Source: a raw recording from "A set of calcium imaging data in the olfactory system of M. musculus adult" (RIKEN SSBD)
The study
In vivo two-photon GCaMP imaging of the adult mouse olfactory system, from sensory neurons to mitral/tufted cells, comparing activity during nasal airflow and during odors at several dilutions.

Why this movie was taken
It is one trial of many in an odor and dilution series, not chosen for what it shows; it may be uneventful. The label 'aa2000' is read as amyl acetate 1:2000. The target, inferred, is mitral/tufted cell dendrites in olfactory bulb glomeruli; GCaMP variant not recorded. Artificial sniffing, one cycle per 0.6 s, is also inferred. Both panels show the same 509 x 24 µm strip (0.66 µm per pixel, enlarged 3x). Top: gray fluorescence, fixed contrast, lightly smoothed. Bottom: dF/F against the mean of 36-41 s, 4 µm blur: black no change, red +30%, yellow +80%, white +150% or more, blue -25%, cyan -50%. 264 frames, 0.106 s apart, each the mean of 3 scans, cover 36.0-63.9 s of a 70 s recording. Odor times are not recorded; onset near 43 s is an estimate from sampled trials of the series. There is no breathing trace and no motion or bleaching correction, so tissue shifts can also change dF/F.

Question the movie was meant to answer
Does fluorescence in this strip change around the presumed odor time, and if so where, in which direction, for how long, and in step with the sniff cycle or not?

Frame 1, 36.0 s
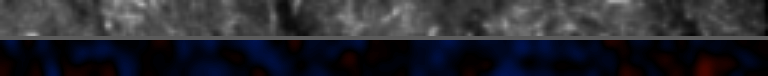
The olfactory bulb's glomeruli are where smell first reaches the brain: axons of sensory neurons expressing one receptor type converge on each glomerulus and release glutamate onto the apical dendrite tufts of mitral and tufted cells. Periglomerular and short-axon cells, with granule cells deeper down, inhibit that relay, so an odor can excite some glomeruli and suppress others. Airflow matters too, because sensory neurons in other work respond to its mechanical force as well as to odorant, and this can pace mitral/tufted firing with each sniff. GCaMP brightens when spikes and synaptic input raise dendritic calcium. The trial probably asks how a dilute ester, read as amyl acetate 1:2000, alters activity already driven by artificial sniffing.

Here the presumed mitral/tufted neuropil is in its pre-odor state. Brighter mottled territories, plausibly tufts of several glomeruli, are separated by dim gaps that could be blood vessels or unlabelled cell-rich borders. Calcium sits close to its baseline mean: small patches slightly below it are interspersed with a few slightly above, the strongest toward one end of the strip. That scatter fits resting fluctuation, sniff phase, noise or slight tissue movement; one frame cannot separate these, and no glomerulus-wide response is evident.

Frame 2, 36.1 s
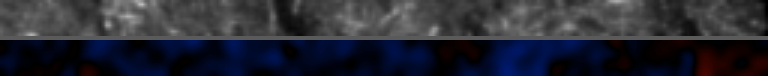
The mitral/tufted neuropil stays in its pre-odor state, with no glomerulus switching on. Across much of the strip calcium sits slightly further below its baseline mean than 0.1 s earlier, while the tissue at one end remains modestly above it, over a somewhat wider area. A shallow dip shared by neighbouring territories could be the trough between sniff-driven bursts, when sensory input wanes and GCaMP is still decaying. In other work, feedback inhibition from periglomerular and granule cells also helps end each burst.

That reading is only a guess: 0.1 s is about a sixth of the presumed sniff cycle, and the change is no larger than frame-to-frame flicker. Fine neuropil texture holds its place to within about 0.2 µm, so sideways brain movement is an unlikely cause, though a slight focus change could produce part of the dip and part of the raised end. Rhythmic return every 0.6 s would favour sniff coupling, though breathing-linked movement could keep the same beat.

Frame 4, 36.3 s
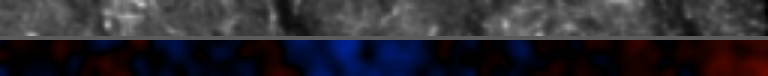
The shallow calcium dip no longer spans neighbouring glomerular territories. Most of the mitral/tufted neuropil has drifted back to around its baseline mean, but the territory beside the dark, vessel-like gap has sunk a little further below it over two successive frames. Neuropil at the far end stays modestly raised, and the raised area has widened. This weakens the earlier idea of one trough shared by the whole strip. If the pattern is neural, glomeruli are probably at different phases of the sniff: in other work, receptor-specific airflow sensitivity and local inhibition shift when each one's mitral and tufted cells fire.

Sideways tissue movement is a weak rival, because fine texture stays in place to within about 0.2 µm while the local dip deepens; a slight focus change is not excluded. These differences remain small, and 0.2 s is only a third of the presumed cycle, so rhythm cannot yet be judged.

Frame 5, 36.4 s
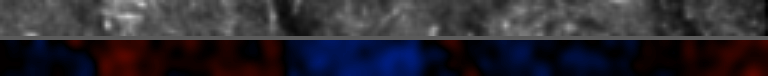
The mitral/tufted neuropil now differs more clearly between neighbouring territories, though no odor-scale response appears. In the territory beside the vessel-like gap, calcium remains low for a third frame, and the dip now fills it evenly and stops near its edges. Dendrites of one glomerulus share sensory input and, in other work, are coupled electrically and through glutamate spillover, so a shared dip with an anatomical border is what a single glomerulus would probably produce. It need not mean active suppression: the baseline mean includes any sniff-driven peaks, so a pause between bursts would also read as negative.

Across the gap, the bright neuropil has risen modestly above baseline while the far end has subsided, so the small rises are not sustained in one place. Opposite changes on either side of the gap argue against a uniform brightness shift, but uneven focus change remains possible. About half a presumed cycle has passed, too little to show rhythm.

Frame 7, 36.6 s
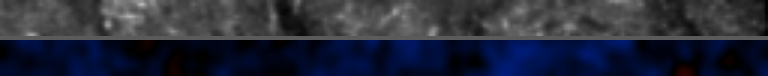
The mitral/tufted neuropil returns to a shallow, nearly strip-wide calcium low, but its territories get there at different times. The low beside the vessel-like gap spread first into the next bright territory, while neuropil across the gap stayed raised for one more frame. That rise then collapsed to slightly below baseline within about 0.1 s. The low is now deepest in the later territory and is easing beside the gap, so that territory's earlier sharp border was brief.

Staggered lows would fit glomeruli leaving their sniff-driven bursts at different phases, as receptor input wanes and, in other work, local inhibition cuts firing short. A similar shared low appeared about 0.5 s ago, near one presumed cycle, which weakly favours sniff coupling; one recurrence is not a rhythm. The fast collapse is a caution: GCaMP usually decays more slowly, though this change is small, so breathing-linked focus shift may contribute. Nothing here resembles an odor response.

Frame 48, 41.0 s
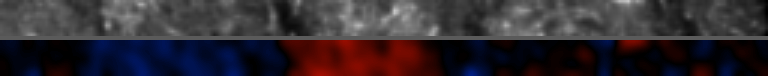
A sniff-like rhythm has run through the mitral/tufted neuropil since 36.6 s: the neuropil across the vessel-like gap, the next bright territory and the far end each rise and fall by about 5% every 0.6 s. That recurrence supports airflow drive. The far end leads the neuropil across the gap by about 0.1 s, which a uniform brightness change would not give.

The territory beside the gap shows no clear beat of this kind, but it has now become more active, holding calcium about 10-15% above baseline. It climbed in two steps, near 40.0 and 40.6 s, each together with a strip-wide beat, and stayed up while its neighbours fell back to or below baseline within about 0.2 s. The raised region is about 100 µm wide, ends at dim borders and brightens in place. That favours one glomerulus with stronger or longer input over sideways movement, though not fully over focus change. The neighbours' low is their usual trough, so it need not mean lateral inhibition.

This precedes the estimated odor onset by about 2 s, so a spontaneous or airflow-driven bout is likeliest, but early odor arrival cannot be excluded.

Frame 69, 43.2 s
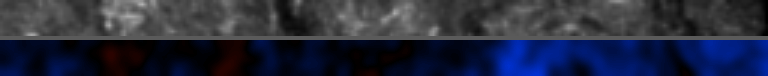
The mitral/tufted neuropil beyond the second dim border has fallen to its lowest calcium so far, about 10-15% below baseline and deepest next to that border, while the glomerulus active at 41.0 s is back near baseline. That glomerulus rose once more near 41.8 s and faded by about 42.3 s, before the presumed odor time, which supports spontaneous or airflow-driven activity.

The new low built up over roughly one presumed sniff cycle: calcium began sinking after 42.4 s, barely rebounded near 42.9 s and fell further through 43.2 s. It spans a bright territory and the far end of the strip, but spares the neuropil on the other side, so it is not a uniform brightness loss. If neural, these glomeruli have probably lost excitatory drive. In other work, calcium drops in mitral/tufted cells nearly always came with a drop in their glutamate input (PMC8059884), which makes direct inhibition by periglomerular and short-axon cells a less likely sole cause.

The timing suits the estimated onset. Fine texture there fades little more than the brightness itself, but a slight focus shift still competes. A low lasting several sniffs would favour odor-evoked suppression.

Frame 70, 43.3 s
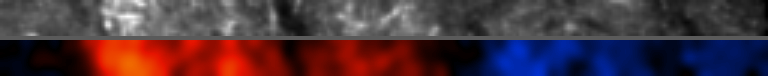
The mitral/tufted tufts on both sides of the vessel-like gap have fired into a strong calcium rise, the largest shown so far, while glomeruli beyond the second dim border stay low. Within 0.1 s the brightest tuft, in the part of its territory farthest from the gap, went from near baseline to about +40-50%, and its neighbours rose roughly 15-30%. So steep a rise fits a synchronous burst, probably as an inhalation carries odor to the epithelium and sensory axons release glutamate together. The tuft's texture brightens in place, so sideways movement is an unlikely main cause.

The low does not lift as these tufts fire, apart from a small easing at the far end. It deepened before this rise appeared, so inhibition triggered by these glomeruli cannot readily explain its start; inhibition from glomeruli outside the strip, lost airflow drive or focus shift still could. The opposed pattern and timing favour odor arrival, but one frame cannot exclude an unusually strong sniff-driven burst. Repetition about 0.6 s later would support sniff-paced odor input.

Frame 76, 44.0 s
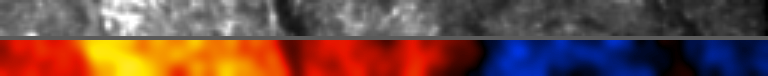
The mitral/tufted tufts on the vessel-like gap's active side have moved from a first burst into sustained excitation, which strengthens the case for odor input. Calcium in the brightest tuft climbed to roughly 80-90% above baseline by 43.5-43.6 s, sagged to about 65% by 43.9 s, then turned up again at 44.0 s. That upturn comes about 0.6 s after the first rise, as sniff-paced receptor input would predict, with GCaMP decay bridging the bursts; it is still a single frame.

The neuropil at the near end, beyond the brightest tuft, was recruited later and more slowly, reaching about +30-35% only by 43.7-43.9 s. Its glomerulus probably receives weaker or later receptor input, though spillover or out-of-focus light from its neighbour could contribute.

Beyond the second border, the low has now outlasted one presumed cycle, with little sniff modulation. Texture holds its position throughout, so brief movement is a poorer explanation; sustained inhibition or lost airflow drive is likelier, but a lasting focus shift remains possible.

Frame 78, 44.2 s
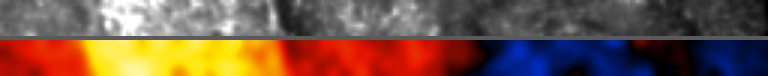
The mitral/tufted tufts between the vessel-like gap and the near-end territory have fired a second burst, which turns the single-frame upturn at 44.0 s into a real rise. Calcium climbs across this whole territory, fastest in the first 0.1 s and then more slowly, to roughly 80-100% above baseline in its brightest part, slightly beyond the first peak. Incomplete GCaMP decay between bursts probably lets the second build on the first, and the 0.6 s spacing fits renewed receptor input with each sniff.

The neighbours do not share this step: the near end and the neuropil across the gap hold around +25-30%. That weakens the idea that the near end merely picks up out-of-focus light or glutamate from the bright tuft, and suggests separate, weaker or differently timed drive.

The lows beyond the second border persist, only marginally shallower. The new burst does not visibly deepen them, so any inhibition there is probably tonic on this timescale, while lost drive or a lasting focus shift remains possible.

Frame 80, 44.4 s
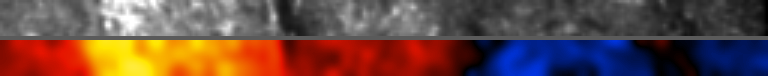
The mitral/tufted tufts are coming down from their second burst, probably because receptor input wanes between inhalations and GCaMP is decaying. Tufts on both sides of the vessel-like gap turn down together in the first 0.1 s; only the near end rises for one more frame, to about +35%, before dropping to about +25%. By now the most active territory has fallen from about +100% to +80% in its core and from about +70% to +45-50% on its gap side, and the neuropil across the gap from nearly +30% to +20%.

The gap side has lost about a third of its rise and the core only about a fifth, so the territory is probably not one uniform unit. It may hold two neighbouring glomeruli, or one glomerulus whose tufts differ in drive or local inhibition. The core remains far above baseline, so excitation outlasts a single sniff.

Beyond the second border, the low deepens slightly as the excited tufts fade, as it did in the previous trough near 43.8 s. A shared sniff trough is therefore likelier than delayed inhibition, though the step is close to flicker, and a small focus shift could lower all the territories together.

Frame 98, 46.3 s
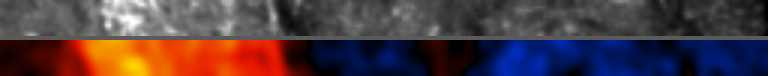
Odor-linked excitation has largely narrowed to one territory. Its mitral/tufted tufts fired two more bursts almost as strong as the second, with the core near +100% at 44.8 and 45.4 s, and then stepped down: the core dips to about +65% at 45.8 s, reaches about +85% at 46.0 s and is now back near +60%. The peaks stay about 0.6 s apart, so sensory input is probably still renewed with each inhalation, on top of calcium that never returns to baseline.

The weaker responders have not kept up. The near end has sunk to about +10%, with small beats on the way, and neuropil across the vessel-like gap has slipped slightly below baseline and misses the latest burst. Adapting receptor input or growing inhibition from periglomerular and short-axon cells could produce such transient responses.

Beyond the second border, the low has lasted about five presumed sniffs, favouring suppression or lost airflow drive over brief movement. It has begun to ease around the bursts, to about -5% at 44.8 and 46.0 s, and deepens again to about -10% or lower between them, so some sniff drive probably still gets through. Focus shift or bleaching may contribute.

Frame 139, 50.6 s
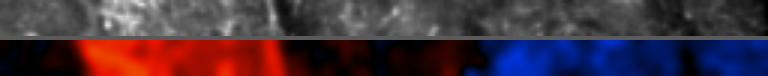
The mitral/tufted tufts of the main responding territory still follow a beat near 0.6 s, but their excitation has weakened since 46.3 s. Their core peaks fell from about +80% at 46.5 s to about +60% near 49 s and +50% at 50.1-50.2 s. The core then sank to about +27% by 50.4-50.5 s and is just starting to turn up. Receptor adaptation, presynaptic inhibition of sensory axons or falling odor concentration could each shrink the bursts, and bleaching may add a little.

The neuropil across the vessel-like gap meanwhile went through a second wave of its own. It rose from about 47.5 s, held roughly +15-30% from 48.2 to 49.3 s and subsided, with a smaller rise to about +17% at 50.2 s and a return to near baseline by 50.6 s. This slow swing resembles its activity before the odor, near 41 s, and runs against the main territory's steady decline, so adaptation alone cannot explain it. Slowly varying excitability or inhibition is one guess.

The near end has lost its response. Beyond the second border the low persists after some 7 s, shallower near the burst and deeper after it. In its nearer territory the beat is only about half its pre-odor size, which fits lost sniff drive better than simple dimming, though a lasting focus shift remains possible.

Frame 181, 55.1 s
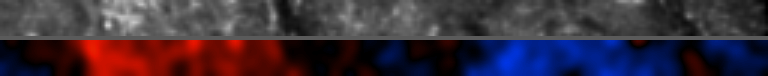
The mitral/tufted tufts of the main responding territory are still excited some 12 s after the estimated onset, and their decline has almost stopped. Since about 51 s their core has swung between roughly +20% and +40-45% with little further loss: it falls to about +18% at 54.7 s, climbs to nearly +40% by 54.9-55.0 s and is falling again. Each burst still adds about 20-25 points, much as at 50.1 s, although the calcium held between bursts is lower. Sniff-paced receptor input probably persists at a steady, adapted level. Whether odor is still present is unknown.

The neuropil across the vessel-like gap waxes and wanes on its own slower course, reaching about +18% at 52.0 s and +10% at 54.2 s, sinking to about -8% between them, and staying near baseline in this cycle. Beyond the second border, the nearer territory remains about 10-15% low, while the far end recovers partly, nearly to baseline at 54.8-55.0 s. That unevenness argues against one uniform focus shift or bleaching. The narrow rise along the dark border there may be tissue displacement, since it follows a sharp edge.

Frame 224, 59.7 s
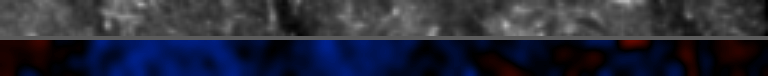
Both sides of the odor-linked pattern have collapsed, and almost at the same moment. After a last full burst near 54.9 s, the core of the main responding territory managed only about +13% at the next beat and was below baseline by 55.8 s. Beyond the second border, calcium rose from about -13% to -3% between 55.3 and 55.5 s and slightly overshot baseline at 56.2 s. Odor drive has probably ended or become too weak, so excitation and suppression lapse together; bleaching cannot produce that recovery.

Since about 56.3 s the main territory has sat about 10% below baseline, yet a weak beat persists, with the core near -3% at 59.1 s and -13% at 59.4 s. Across the vessel-like gap the low reaches about -15% at 59.3 s and then eases to about -7%. Receptor adaptation, which in other work still lowered glomerular odor responses after a 30 s odor (PMC4585128), lingering inhibition or post-burst potassium currents could each hold tufts below their airflow-driven baseline. The once-suppressed neuropil lies close to baseline, dipping to about -10% near 59.3-59.4 s. Its texture is slightly crisper than before, so a reversed focus shift remains possible.

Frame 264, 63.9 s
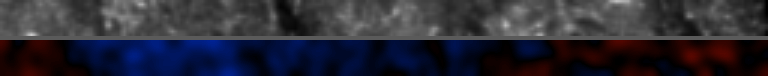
The glomerular network has settled back into a weak, sniff-like rhythm, but around a lowered level in the territory the odor excited most. Its mitral/tufted tufts have averaged about 10% below baseline since 56.3 s, more than 7 s, while the core still swings between about -7% and -15% in the latest cycle. That beat is about half its pre-odor size, so airflow drive is probably reduced rather than gone. Receptor adaptation that also blunts airflow responses, or lingering inhibition of the sensory terminals, could explain so selective a low; potassium currents after the bursts would probably fade sooner.

Across the vessel-like gap, the tufts fired a bout of their own: calcium jumped from about -7% at 61.1 s to about +16% at 61.5 s and held near +10% until 62.1 s, with no comparable rise in the other territories. It resembles the bout before the odor, so this glomerulus can probably become active without odor. Its calcium has since touched baseline at 63.4 s, sunk to about -8% by 63.6-63.7 s and begun to rise. The once-suppressed glomeruli share that last timing from a higher level, the far end reaching about +8% at 63.4 s. This fits returning airflow drive, though breathing-linked focus change is not excluded. The nearer of them still averages about 5% low while the near end is at baseline, so bleaching alone cannot explain the pattern, but local focus drift could.

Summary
In olfactory bulb glomeruli, sensory axons drive mitral/tufted tufts while local interneurons restrain them, so one odor can excite some glomeruli and suppress others. From 36 to about 42.5 s, most of these presumed tufts rose and fell by about 5% every 0.6 s, a weak beat that fits airflow drive; the neuropil across the vessel-like gap instead showed a slower bout at 40-42 s. Neuropil beyond the second dim border then sank 10-15% between about 42.5 and 43.2 s. Tufts on both sides of the gap rose at 43.3 s. The main territory's core reached about +100%, strongest from about 44 to 45.5 s, and kept beating as it weakened. The near end responded only briefly, and neuropil across the gap in separate waves.

Excitation settled by about 51 s to a rhythmic plateau of roughly +20-45% in the core, then collapsed in under 1 s around 55.5 s, just as the low beyond the second border lifted. That favors withdrawal of drive over gradual adaptation. The main territory then stayed about 10% low to 63.9 s with a weaker beat.

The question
Yes: fluorescence changes near the presumed odor time, in both directions. The main territory rises from 43.3 s and stays raised for about 12 s, with bursts averaging 0.59 s apart; neighbors respond more weakly or briefly. Beyond the second border, signal sinks from about 42.5 s, stays low until about 55.3 s with a beat about half its former size in the nearer territory, and is near baseline within about 0.3 s. The movie answers clearly for the rise, its place and duration, and fairly well for the fall. Sideways movement stays below about 0.8 µm, and texture in the low softens beyond the dimming mainly in the first second or so, so a lasting focus shift is less likely but not excluded. Without odor or breathing traces, neither odor causation nor sniff locking is proven.

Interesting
1. Suppression began roughly 0.5-0.9 s, about one sniff, before excitation in this strip, yet both ended together. In other work, suppressed calcium in mitral/tufted cells nearly always came with reduced glutamate input (PMC8059884), and the smaller beat here fits lost sensory drive, though inhibition recruited by glomeruli outside the strip remains possible. Confidence is low to moderate, because the onset is gradual and focus is not measured. Glutamate imaging with a calcium-independent reference, blank-air trials and inhibitory blockade would test this.

2. The most excited territory stayed about 10% low for more than 7 s afterward and kept only about half its earlier beat, while formerly suppressed tissue largely recovered. Receptor adaptation or presynaptic inhibition could also blunt airflow drive. I am fairly sure of the signal difference, but not its cause. Imaging sensory terminals alongside mitral/tufted tufts, across odor durations and with GABA-B blockade, could separate these.

3. Neuropil across the gap showed separate bouts of about 1-2 s: at 40-42 s, at odor onset, near 48-49, 52 and 54 s, and again at 61.5 s. It showed no clear 0.6 s beat before the odor, so its waxing and waning during the odor may be its own slow fluctuation rather than odor gating. Confidence is moderate from one trial. Long blank-air recordings with breathing traces would show how often it does this without odor.

